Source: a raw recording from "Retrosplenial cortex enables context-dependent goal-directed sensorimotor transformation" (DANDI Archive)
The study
Thirsty head-fixed mice learn to lick for water within 1 s of a 3 ms single-whisker deflection, but only during one of two background noises, alternating every 20 trials; licking after a 10 ms tone is always rewarded. It asks how context changes cortical activity flow from sensation to movement.

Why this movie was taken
One of many sessions, not chosen for what it shows. Awake female mouse RD055; left dorsal cortex by widefield fluorescence through the cleared skull; no single cells. GCaMP6f in layer 2/3 excitatory neurons (line inferred): brighter means more population calcium, but blood volume also alters brightness (no haemodynamic correction). One dF/F panel minus each pixel's 25th percentile, black -1.9%, white +4.5%; 15 raw frames averaged, 0.15 s per frame, 0-29.85 s; smoothed; motion and bleaching uncorrected. Pixels 27.8 µm. Anterior right, lateral up, midline bottom; top right corner is outside the brain and can flicker. Pink noise (whisker rewarded). Whisker deflections 2.9 and 16.1 s (first licks ~3.8, ~16.6 s, water); 24.0 s no-stimulus trial, no lick response. Other movements unlisted. Approximate positions (x from left, y from top, %): whisker S1 (36,42), whisker S2 (34,26), auditory (26,18), tongue/jaw S1 (61,41), tongue/jaw M1 (74,52), anterolateral motor (80,66), whisker M1/M2 (70,81), retrosplenial (43,90).

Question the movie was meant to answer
Does cortical fluorescence change around the whisker, lick and no-stimulus events or between them, and where and when?

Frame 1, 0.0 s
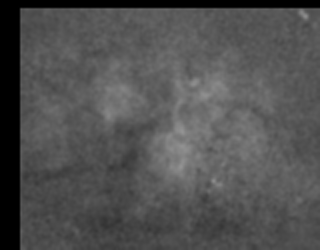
The left dorsal cortex of an awake, thirsty mouse is near its quiet baseline, 2.9 s before the first whisker deflection. GCaMP6f in layer 2/3 excitatory neurons brightens as calcium enters during spiking, so each patch reports a population of cells and their processes, with blood volume mixed in.

A whisker deflection normally travels through brainstem and thalamus to whisker S1, which excites whisker S2 and whisker motor cortex. In trained mice, activity can then reach anterolateral and tongue/jaw motor areas that help drive licking. Pink noise tells this mouse that the whisker pays, so the experiment asks whether the touch is passed on to movement, and how activity differs without a stimulus.

Activity is low but uneven. Whisker S1 is modestly raised, as are a region between it and the midline farther forward, probably limb S1, and patches around tongue/jaw S1 and M1. Retrosplenial cortex and whisker M1/M2 sit lower. This pattern could reflect spontaneous activity or small whisker or limb movements, but one frame cannot show whether it is rising or fading. The dark streak running back from behind limb S1 is probably a vessel, so its dimness need not mean quiet neurons.

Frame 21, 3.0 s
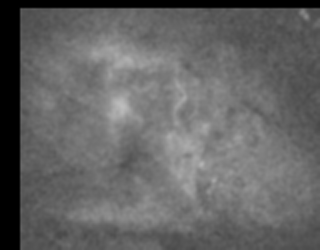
Touch adds a compact bright focus in whisker S1 and a rise in whisker S2 to activity that was already building. S1 begins to rise in the 0.15 s that contains the deflection and is higher by 3.0 s, which fits the touch volley arriving through the thalamus and spreading to S2. Blood volume usually responds more slowly, so calcium probably dominates this early focus; in a related whisker task, a calcium-insensitive fluorophore showed no such rapid response (PMC8285666).

Not all of the pattern is evoked. Activity around whisker and limb S1 waxed and waned before the touch, so the raised whisker S1 at 0.0 s was probably passing spontaneous activity. A band through whisker S2, reaching toward auditory cortex and tongue/jaw S1, had also brightened at 2.7 s, just before the deflection; touch strengthens it by about 0.8%.

Limb S1, much of frontal cortex, including whisker M1/M2, and most strongly a strip of retrosplenial cortex also brighten. The frontal rise is diffuse, with no distinct tongue/jaw or anterolateral motor focus. Midline and frontal areas can brighten without a calcium indicator (PMC8285666), so blood or brain movement may contribute. The first lick is still about 0.8 s away, so licking itself cannot explain the rise, but arousal, whisking or body movement might.

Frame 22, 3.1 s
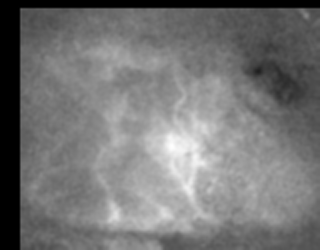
Within about 0.15 s the peak of activity leaves whisker S1 and moves to limb S1. The compact whisker S1 focus loses about half its contrast with the surrounding cortex, so the sharp touch response is brief, as expected from a 3 ms deflection. Whisker S2 still rises slightly, which would fit later or longer-lasting input there. Limb S1, only modestly raised before, roughly doubles its signal to become the brightest cortex, and retrosplenial and frontal cortex also rise.

This probably reflects a limb or body movement beginning after the touch, perhaps a startle or preparation to lick, although no movement record confirms it. Frontal activity remains broad, with no separate tongue/jaw or anterolateral motor focus.

Not all the change need be calcium. The sharp branches running from limb S1 toward the midline, and others reaching retrosplenial cortex, look like vessels, and the cortex's anterolateral edge abruptly dims. In a GFP control mouse doing the same task, midline vessels and retrosplenial cortex brighten and a similar edge patch darkens soon after touch, so both probably report blood or brain movement here. Limb S1 rises by less than 1% in that mouse over the first 0.5 s, so most of its larger jump here is probably calcium.

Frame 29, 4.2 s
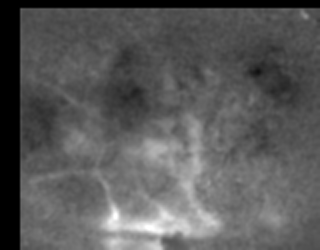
The wave of activity that followed the touch peaks and largely fades before or around the first lick at about 3.8 s. Limb S1 is strongest at 3.3 s, where it reaches the display ceiling, and its rise spreads forward and laterally into tongue/jaw S1 while frontal cortex brightens diffusely. By 3.9 s most of this has subsided. Because the rise precedes the lick, it probably includes preparation or an earlier body movement; no separate anterolateral motor focus marks the lick itself.

Whisker S1 does more than recover: it falls steadily from 3.1 s, drops below its pre-touch level by about 3.8 s, and is now among the darkest cortex. Inhibition following the touch volley could lower calcium, but blood delivered to the recently active area would also absorb light, and the two cannot be separated here.

Retrosplenial cortex instead stays raised and becomes the brightest region, strongest near 4.1 s. This could reflect arousal or movement, but its signal joins sharp vessel branches beside the midline. A GFP control mouse shows the same midline brightening around licking, so a blood shift or brain movement probably contributes heavily.

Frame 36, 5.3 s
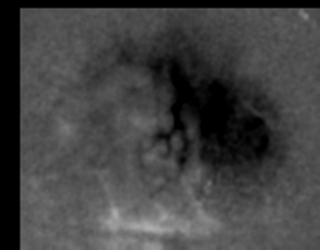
Blood is probably pooling over the orofacial cortex now that licking has begun. From 4.5 s, sharp branching vessels darken between whisker S1 and tongue/jaw S1. They thicken and reach into limb S1, while tongue/jaw S1 and M1 dim around them, becoming the darkest cortex by 5.3 s. Active cortex typically dilates its arteries within about a second, and the added haemoglobin absorbs light. This dimming, about 1.5 s after the first lick, therefore need not mean silent neurons and could mask calcium activity related to licking. The last step, within about 0.15 s, is fast for blood alone, so falling calcium or brain movement may contribute.

Before this, limb S1 brightens a second time, at 4.3 to 4.5 s, then fades by 4.8 s. That brief rise looks more like calcium, perhaps from body or paw movement during licking or drinking. Whisker S1 recovers to near its surroundings, so its dimming was transient, and the retrosplenial rise weakens without disappearing.

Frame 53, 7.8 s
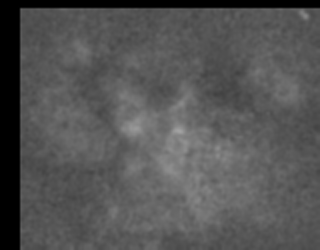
Blood probably drains from the orofacial cortex as the response to licking winds down. The darkening of its vessels and of tongue/jaw S1 and M1 peaks near 5.7 s, about 2 s after the first lick, then mostly clears by 6.9 s. This seconds-long course, with sharp vessels embedded in it, supports a large haemodynamic part; a GFP control mouse shows a comparable darkening after its lick. The retrosplenial rise collapses between 5.9 and 6.2 s, perhaps as movement or arousal eases.

As the dimming lifts, local activity reappears without a whisker deflection. Whisker S1 brightens by about 1.5% within 0.15 s at 6.5 s and stays raised to 6.8 s, followed by cortex behind it, probably visual or parietal, at 6.9 to 7.4 s. A second, smaller focus then flares at the medial edge of whisker S1 at 7.5 to 7.7 s, locally as strong as the touch response. Self-generated whisking or spontaneous spread could explain both. A patch lateral to anterolateral motor cortex flares earlier, at 6.2 s, but lies near the brain's edge, so brain movement may contribute.

By 7.8 s the medial focus is fading, with a diffuse weak rise in limb S1 and medial frontal cortex. The cortex is again in a low, shifting state resembling that before the touch.

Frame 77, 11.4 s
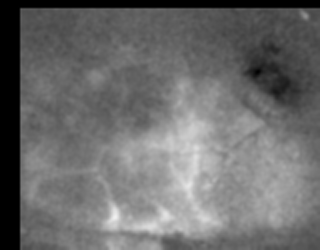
Without a whisker deflection, the cortex produces bouts of activity, ending in a widespread event that probably accompanies movement or arousal. Limb S1 brightens at 8.4 s and fades by 9.0 s, then rises more strongly at 9.3 to 9.5 s with medial whisker S1 and the cortex behind limb S1. As this subsides, whisker S1 forms a local focus at 9.9 s and its medial edge another at 10.4 s. Such brief rises fit population calcium during small limb or whisker movements, or spontaneous spread.

After a quiet spell at 10.8 to 11.0 s, limb S1, retrosplenial and medial frontal cortex brighten together within about 0.3 s, from 11.1 s, while whisker S1 stays comparatively dim. This resembles the pattern at 3.1 to 4.2 s, so much of that later post-touch response need not be specific to touch or licking.

Calcium probably contributes to the broad rise, but sharp bright vessels and paired light-dark edges near the midline suggest brain movement, perhaps with a blood shift. The patch lateral to anterolateral motor cortex, bright at 8.4 and 9.3 s, now turns very dark, making it an unreliable guide to neuronal activity.

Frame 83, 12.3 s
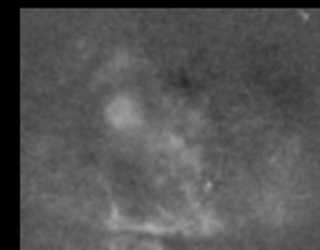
Limb S1 fires a strong, brief burst, then activity shifts to whisker S1 without a whisker deflection. Limb S1 peaks at 11.6 s, brighter than its surroundings, and largely fades by 12.0 s. This speed and local focus fit population calcium, probably from a limb or body movement.

Whisker S1 stays dim during that burst, then forms a compact focus at 12.0 s that strengthens through 12.3 s, with a fainter rise in whisker S2. Self-generated whisking or contact could drive both areas, as could spontaneous activity spreading through their connections. The focus builds over about 0.45 s and reaches about 1.5%, slower and weaker than the touch response at 3.0 s (about 2.4%), which suggests more prolonged or less synchronous input.

The bright midline vessels and the dark patch near the brain's edge persist until 12.0 s, then fade together, so brain displacement probably outlasted the limb S1 burst and then relaxed. A small dark spot now lies between whisker and tongue/jaw S1, where vessels darkened after licking; blood may be gathering there again.

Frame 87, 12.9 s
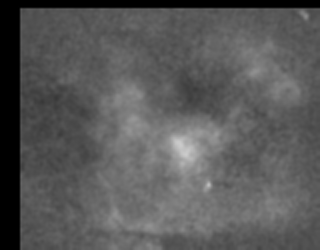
Limb S1 fires again as a new body or limb movement probably begins. It is quiet through 12.8 s, then becomes the brightest cortex within about 0.15 s, too fast for blood alone and fitting population calcium. The unreliable patch lateral to anterolateral motor cortex flares with it, as at 8.4 and 9.6 s, so brain movement probably accompanies the burst.

Before this, the compact whisker S1 focus spreads and softens by 12.4 s, and activity lingers at its medial edge while whisker S2 fades. Retrosplenial and medial frontal cortex form a raised band along the midline at 12.6 to 12.8 s, perhaps from whisking or arousal, which weakens as limb S1 fires.

Small dark spots extend from between whisker and tongue/jaw S1 toward limb S1 at 12.4 to 12.6 s, about 1 s after the earlier limb burst. Blood arriving in response is plausible, and without a recorded lick here, such darkening need not signal licking.

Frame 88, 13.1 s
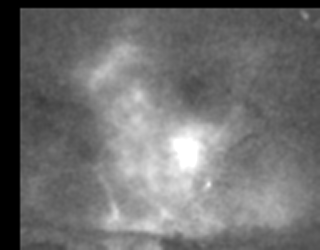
Limb S1's burst grows into the core of a widespread cortical event, with no whisker deflection to trigger it. In about 0.15 s its focus expands and reaches the display ceiling, so its true peak is hidden. Such a fast, local rise fits strong population calcium, probably sensory feedback and motor-related input from a limb or body movement.

Activity also rises in medial whisker S1, the cortex behind limb S1, retrosplenial cortex and medial frontal cortex, including whisker M1/M2. A sharp oblique band brightens by about 2% across whisker S2, far more than auditory cortex. Because whisker S1 rises in the same step, S2 could be receiving relayed whisker input from self-generated whisking, or body-related input of its own. Tongue/jaw S1 rises only weakly and tongue/jaw M1 only with the diffuse frontal increase, arguing against a strong orofacial response, though blood absorption could mask one.

Sharp vessels beside retrosplenial cortex brighten too, so brain movement or blood probably adds there. The patch near the anterolateral edge fades while limb S1 climbs, so that displacement does not explain the limb burst.

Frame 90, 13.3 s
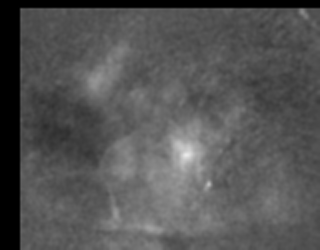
The widespread event collapses as its drive ends, after one last spread within somatosensory cortex. At 13.2 s limb S1 is still at the display ceiling, and the cortex just behind and medial to it, probably hindlimb or trunk S1, brightens. This fits movement feedback recruiting more of the body map. Whisker S1 is already fading slightly.

Within the next 0.15 s most of the cortex dims, leaving a small limb S1 focus. GCaMP6f can fall this fast once spiking stops, but the vessels beside retrosplenial cortex dim too, so relaxing brain movement probably exaggerates the drop. The patch lateral to anterolateral motor cortex turns dark at 13.2 s and largely recovers by 13.3 s, again suggesting displacement.

The band across whisker S2 outlasts whisker S1, and as it fades its brightest part lies at its posterior-medial end, near whisker S1, rather than toward auditory cortex. S2 activity therefore persists briefly after S1, through input of its own, local recurrence or slower calcium decay; sound-driven auditory activity fits poorly. Cortex behind whisker S1, probably visual, falls below its surroundings; reduced activity or blood could explain this.

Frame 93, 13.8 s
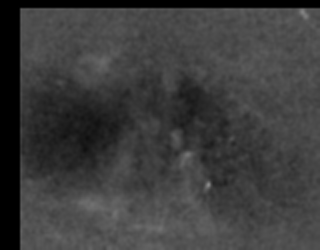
Neuronal drive to the body areas keeps falling, while blood probably arrives in its wake. Limb S1 shrinks from a focus to two faint remnants by 13.8 s, and retrosplenial and medial frontal cortex return near baseline as the vessels beside the midline fade. The band across whisker S2 rises once more at 13.7 s, so a last weak input may interrupt the decline there. Cortex behind limb S1 stays level at that moment and stands out mainly because its surroundings darken.

From 13.5 s a dark patch grows beside tongue/jaw S1, where vessels darkened after licking, and spreads medially in front of limb S1. Coming 0.6 to 0.9 s after the limb burst began, it fits arterial dilation adding haemoglobin, again without a recorded lick.

The deepest dimming is elsewhere: probable visual cortex darkens smoothly and the dimming expands toward whisker S1. That area showed no matching burst, so locally triggered blood flow explains it less well. Reduced neuronal activity is plausible, but a broader blood-volume change remains possible.

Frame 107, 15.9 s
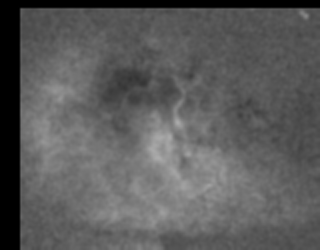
The cortex moves from fading limb activity into a brief orofacial event, then a posterior and midline state that precedes the second touch. Limb S1 darkens around 14.1 s, about 1 s after its burst, as expected if blood follows activity, and this largely clears by 14.6 s.

At 14.7 to 14.9 s, tongue/jaw S1, its lateral neighbour toward whisker S2 and tongue/jaw M1 brighten together by more than 1%. This fast rise fits population calcium, perhaps from an unrecorded lick or jaw or face movement. It is gone by 15.0 to 15.2 s, except that the lateral focus flares again at 15.6 s.

Probable visual and retrosplenial cortex then dominate at 15.2 s, perhaps reflecting arousal, so the visual dimming at 13.8 s was transient. Whisker S1 darkens at the same time; reduced activity, inhibition or added blood could each explain this. By 15.9 s limb S1 and medial frontal cortex are raised, while lateral whisker S1 stays dim. The deflection 0.2 s later will therefore meet an active, uneven cortex. Sharp bright vessels near tongue/jaw S1 suggest blood loss or brain movement.

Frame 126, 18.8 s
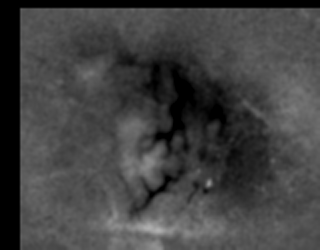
The second rewarded touch drives whisker areas only weakly before body and orofacial activity take over, followed by a blood response. At 16.2 s whisker S1 and S2 rise by about 0.8 and 0.5% from a depressed start, without the bright compact focus of 3.0 s. The place and timing fit touch input, though medial cortex begins to rise too. By 16.7 s both are below their pre-touch level, and darkening around S2 and auditory cortex deepens; inhibition, fading posterior activity or blood could explain it.

Limb S1 surges to the display ceiling by 16.4 s. Tongue/jaw S1 climbs with it, before the first lick at about 16.6 s, and peaks near 16.7 s, so preparation or jaw movement probably adds to later tongue and jaw feedback. Limb activity returns, centred medially at 17.3 s, probably hindlimb or trunk S1, and broad at 17.9 s, suggesting continued body movement while drinking. A compact focus beside whisker S2, toward auditory cortex, appears by 17.3 s and lasts over 1 s; repeated licking sounds or whisker movement are plausible.

From 17.9 s, vessels beside tongue/jaw S1 darken, thicken and branch into limb S1 as tongue/jaw S1 and M1 dim. This recurrence 1.3 to 2.2 s after a lick, and a similar darkening in a GFP control mouse, support the haemodynamic reading. Bright midline vessels and the dark anterolateral-edge patch, also seen with GFP, suggest brain movement or blood.

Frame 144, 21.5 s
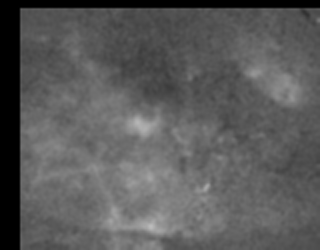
Limb S1 probably receives the strongest blood response of the movie, in the wake of the body movement around the second reward. The dark vessels widen by 19.2 s, then the tissue between them, still bright at 18.8 s, darkens to the display floor by 19.6 s. Vessels before tissue could mean large arteries dilate before smaller vessels fill, but in whisker S1 dilation onsets overlap along the vascular tree (PMC8270975), so fading calcium may explain much of the later tissue drop. The core moves medially from tongue/jaw S1 to limb S1, about 1.7 s after broad limb activity, so this dimming extends beyond orofacial cortex.

By 20.1 s the tissue has lightened, in a step of about 0.15 s that is fast for blood alone, leaving sharp vessels that nearly vanish by 21.0 s.

Without a touch, the medial edge of whisker S1 brightens at 19.2, 20.6 and 21.5 s, perhaps from bouts of whisking or spontaneous activity. Probable visual cortex flares at 21.0 s and fades, and retrosplenial cortex rises again, perhaps with arousal. The anterolateral-edge patch is bright from 19.2 s, fades while the dimming is deepest, and returns at 20.1 s in the same step as the tissue lightens, so a shift in brain position may contribute to that step.

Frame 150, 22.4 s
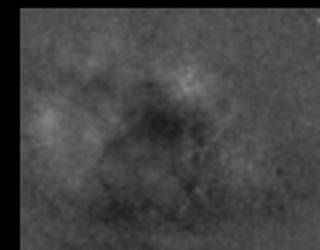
A burst appears almost at once across whisker S1's medial edge and the limb and trunk map without a whisker deflection, then fades last in posterior-medial body cortex; self-generated whisking with limb movement is a likely cause. By 21.6 s the focus at the medial edge of whisker S1 strengthens sharply, joined by two patches in and near limb S1, by cortex behind limb S1, already raised at 21.5 s, and by a small spot near auditory cortex. The rise within about 0.15 s fits population calcium. Whisker S1 fades first, while activity behind limb S1, probably in trunk S1 or parietal cortex, lasts until about 22.1 s.

Vessels around the limb patches darken from 21.9 s, then tissue between whisker and limb S1 dims through 22.4 s. This onset, 0.3 to 0.5 s after the burst, fits arriving blood combined with falling calcium. Retrosplenial cortex also sinks from raised to dark.

Meanwhile cortex lateral to tongue/jaw S1 brightens from 22.1 s, perhaps with a face movement, and probable visual cortex follows. The anterolateral-edge patch vanishes between 21.6 and 21.8 s, so a displacement that suddenly relaxed is plausible.

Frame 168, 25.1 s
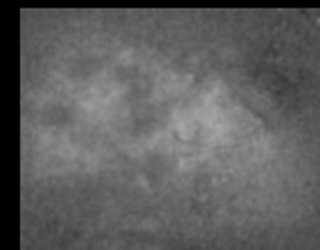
Orofacial cortex is already active when the no-stimulus trial begins and brightens again about 1 s later, although the mouse does not lick in response. After the blood-like darkening clears by 22.8 s, the posterior edge of whisker S1 flares at 23.3 s, and a broader rise covers whisker S1 and tongue/jaw S1 at 23.6 s. A focus between tongue/jaw and limb S1 then appears by 23.9 s and lasts to 24.2 s, with separate spots in probable visual cortex and near auditory cortex. With no touch to drive it, and an onset before the trial, this fits population calcium from a small jaw, face or paw movement, or spontaneous activity. Tongue/jaw S1 activity is therefore not a reliable sign of a rewarded lick. Whisker S1 shows no compact focus at 24.1 s, unlike at 3.0 s.

From 24.3 to 24.6 s, limb S1 and its surroundings dim, probably through falling calcium plus arriving blood, while cortex behind whisker S1 stays raised. By 25.1 s, a broader rise covers tongue/jaw S1 and M1 and spreads weakly into frontal cortex. The dark anterolateral-edge patch and sharp vessel edges return with it, so brain movement probably contributes.

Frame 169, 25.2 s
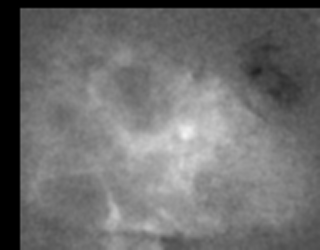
Limb S1 is recruited into the orofacial rise, and within about 0.15 s the activity becomes a widespread event, probably as a paw or body movement begins. A compact focus appears at the lateral edge of limb S1, probably forelimb cortex beside tongue/jaw S1, and a raised band links it to the medial edge of whisker S1. Such a fast rise fits population calcium from movement-related input and feedback, although a dark vessel beside the focus fades at the same time, so displacement may sharpen it.

Retrosplenial and frontal cortex, including whisker M1/M2, rise diffusely, while lateral whisker S1 toward S2 stays dim. This closely resembles 11.4 s, and it comes 1.2 s after a no-stimulus trial without a lick response, so neither touch nor rewarded licking is needed to produce it.

The midline vessels brighten with sharp light-dark edges and the anterolateral-edge patch darkens further, so brain movement probably inflates the retrosplenial signal most.

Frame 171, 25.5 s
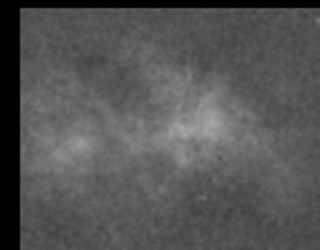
Drive to most of the cortex collapses, leaving somatosensory activity that outlasts the widespread event. By 25.4 s, retrosplenial and frontal cortex, including whisker M1/M2, have dropped sharply. The bright midline vessels and the dark anterolateral-edge patch vanish in the same step, so brain displacement probably relaxed then. This supports the view that movement inflated the broad rise, especially near the midline.

Limb S1 and tongue/jaw S1 stay raised at 25.4 s after those displacement signs have gone, so their signal is more likely calcium, perhaps from continuing paw or jaw feedback. Their activity shifts slightly forward, from the limb S1 focus toward tongue/jaw S1, then weakens by 25.5 s. Lateral whisker S1 remains dim throughout.

Cortex behind the medial part of whisker S1, probably parietal or anterior visual, forms a small focus at 25.5 s as the body areas fade. This sudden, local rise fits population calcium, perhaps spontaneous or linked to arousal. No clear blood-like darkening has yet followed the limb burst.

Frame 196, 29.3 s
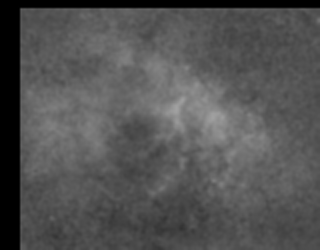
Blood probably reaches the body areas after the limb burst, then whisker areas become active without a deflection. The darkening missing at 25.5 s is clear by 26.0 s, deepest between tongue/jaw and limb S1 and extending to medial whisker S1. About 0.8 s after the burst, this fits added haemoglobin combined with falling calcium.

By 26.7 s much of it has lifted, and a focus appears between whisker S1 and S2, with activity spreading around it. Self-generated whisking or spontaneous activity could drive this; it fades by 27.3 s. The anterolateral-edge patch is bright from 26.6 to about 28.4 s, resembling sustained displacement.

Limb S1 and medial cortex darken again from 27.3 s, deepest at 27.6 s, and more medially at 28.7 s, reaching retrosplenial cortex. By then a vessel beside tongue/jaw S1 is bright, not dark, so simple arterial dilation fits less well; reduced calcium, vessel constriction or displacement may contribute.

Probable visual cortex brightens broadly at 28.4 to 28.7 s, then activity shifts to a focus in tongue/jaw S1 at 28.8 to 29.1 s that softens into tongue/jaw S1 and M1 by 29.3 s, perhaps with face movement.

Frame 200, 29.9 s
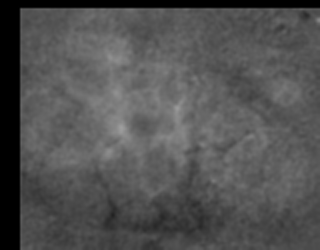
Activity moves from orofacial to posterior cortex as the recording ends, again without a whisker deflection. Tongue/jaw S1 and M1 fade by 29.6 s, so their rise was brief, while probable visual cortex brightens broadly behind whisker S1. This fits population calcium in a different network, perhaps linked to arousal or spontaneous. Frontal cortex rises weakly and diffusely at 29.7 s.

By 29.9 s the visual rise weakens, leaving small foci at the posterior-medial edge of whisker S1 and another between whisker S2 and auditory cortex. Whisking or self-made sound could drive them, but sharp vessel edges appear near tongue/jaw M1, so brain movement may contribute.

Limb S1 recovers toward its surroundings, while retrosplenial cortex and a vessel beside it darken; added blood or displacement could explain this. The vessel beside tongue/jaw S1 stays bright, so no arterial dilation is evident there yet.

The cortex thus ends in shifting activity, much of it comparable to that around touches and licks.

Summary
Layer 2/3 excitatory populations brighten as spiking admits calcium, while blood volume also changes brightness. By 3.0 s, about 0.1 s after a whisker deflection, a compact focus formed in whisker S1 and whisker S2 rose, on top of an S2 band already present at 2.7 s. The S1 focus halved in contrast by 3.1 s as limb S1 took over, peaking near 3.3 s, before the first lick. The second touch raised whisker S1 and S2 only weakly (16.2 s), then limb S1 (16.4 s) and tongue/jaw S1, which climbed before the lick and peaked near 16.7 s.

Limb S1 also burst without touch at 9.3, 11.6, 12.9 to 13.2 and 25.2 s, sometimes with retrosplenial and frontal cortex, probably during body movement. Whisker S1 or its medial edge (6.5, 7.6, 10.4, 12.0 to 12.3 s), orofacial (14.8 s) and probable visual cortex (21.0 s) were active at other times. Dark vessels and tissue often followed limb bursts or licks by about 0.5 to 2 s, most strongly at 19.6 s, probably as blood arrived. Brain movement probably added sharp vessel edges.

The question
Partly. Fluorescence changes around both touches and both lick periods, and often as strongly between them. The clearest local touch response is whisker S1 and S2 at 3.0 s; after 16.1 s the same areas rise by only about 0.8 and 0.5%. Limb, tongue/jaw and frontal rises precede licking in both trials, but similar limb and frontal patterns occur without touch (11.4, 13.1, 25.2 s). Around the no-stimulus trial, a tongue/jaw and limb focus is present before 24.0 s, so nothing clearly begins with it. No distinct anterolateral motor focus marks licking. Midline vessels and retrosplenial cortex brighten and orofacial cortex darkens in a GFP control mouse too, so these changes do not by themselves report calcium. Two touches in one context, without movement records or haemodynamic correction, cannot show how context routes touch to movement.

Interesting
1. Limb S1 dominates many events, including those without touch. Body movement or arousal may account for much apparently task-related activity; in a related delayed-lick task, widespread delay activity largely tracked anticipatory movements (PMC8285666). The recurrence is clear; the cause is only probable. Paw and face video with a regression model, or local anaesthesia of the limb, could test it.

2. Darkening follows limb bursts, first in vessels and then in the tissue between them (17.9 to 19.6 s), and could hide calcium activity. I am confident that blood contributes, since vessels and orofacial tissue also darken after licking with GFP, less so how much, since calcium also falls; a bright vessel at 28.7 s fits poorly with simple dilation. Reflectance imaging at haemoglobin-sensitive wavelengths in the same mouse would separate them.

3. Whisker S1 falls below its pre-touch level after both touches (3.8 to 4.4 s, and from 16.7 s). Inhibition might limit further touch input, or blood might absorb light. Confidence is low, with two examples, and whisker S1 also darkened without touch at 15.3 s. Averaging many deflections with haemodynamic correction, while recording interneurons and excitatory spiking, would distinguish these.

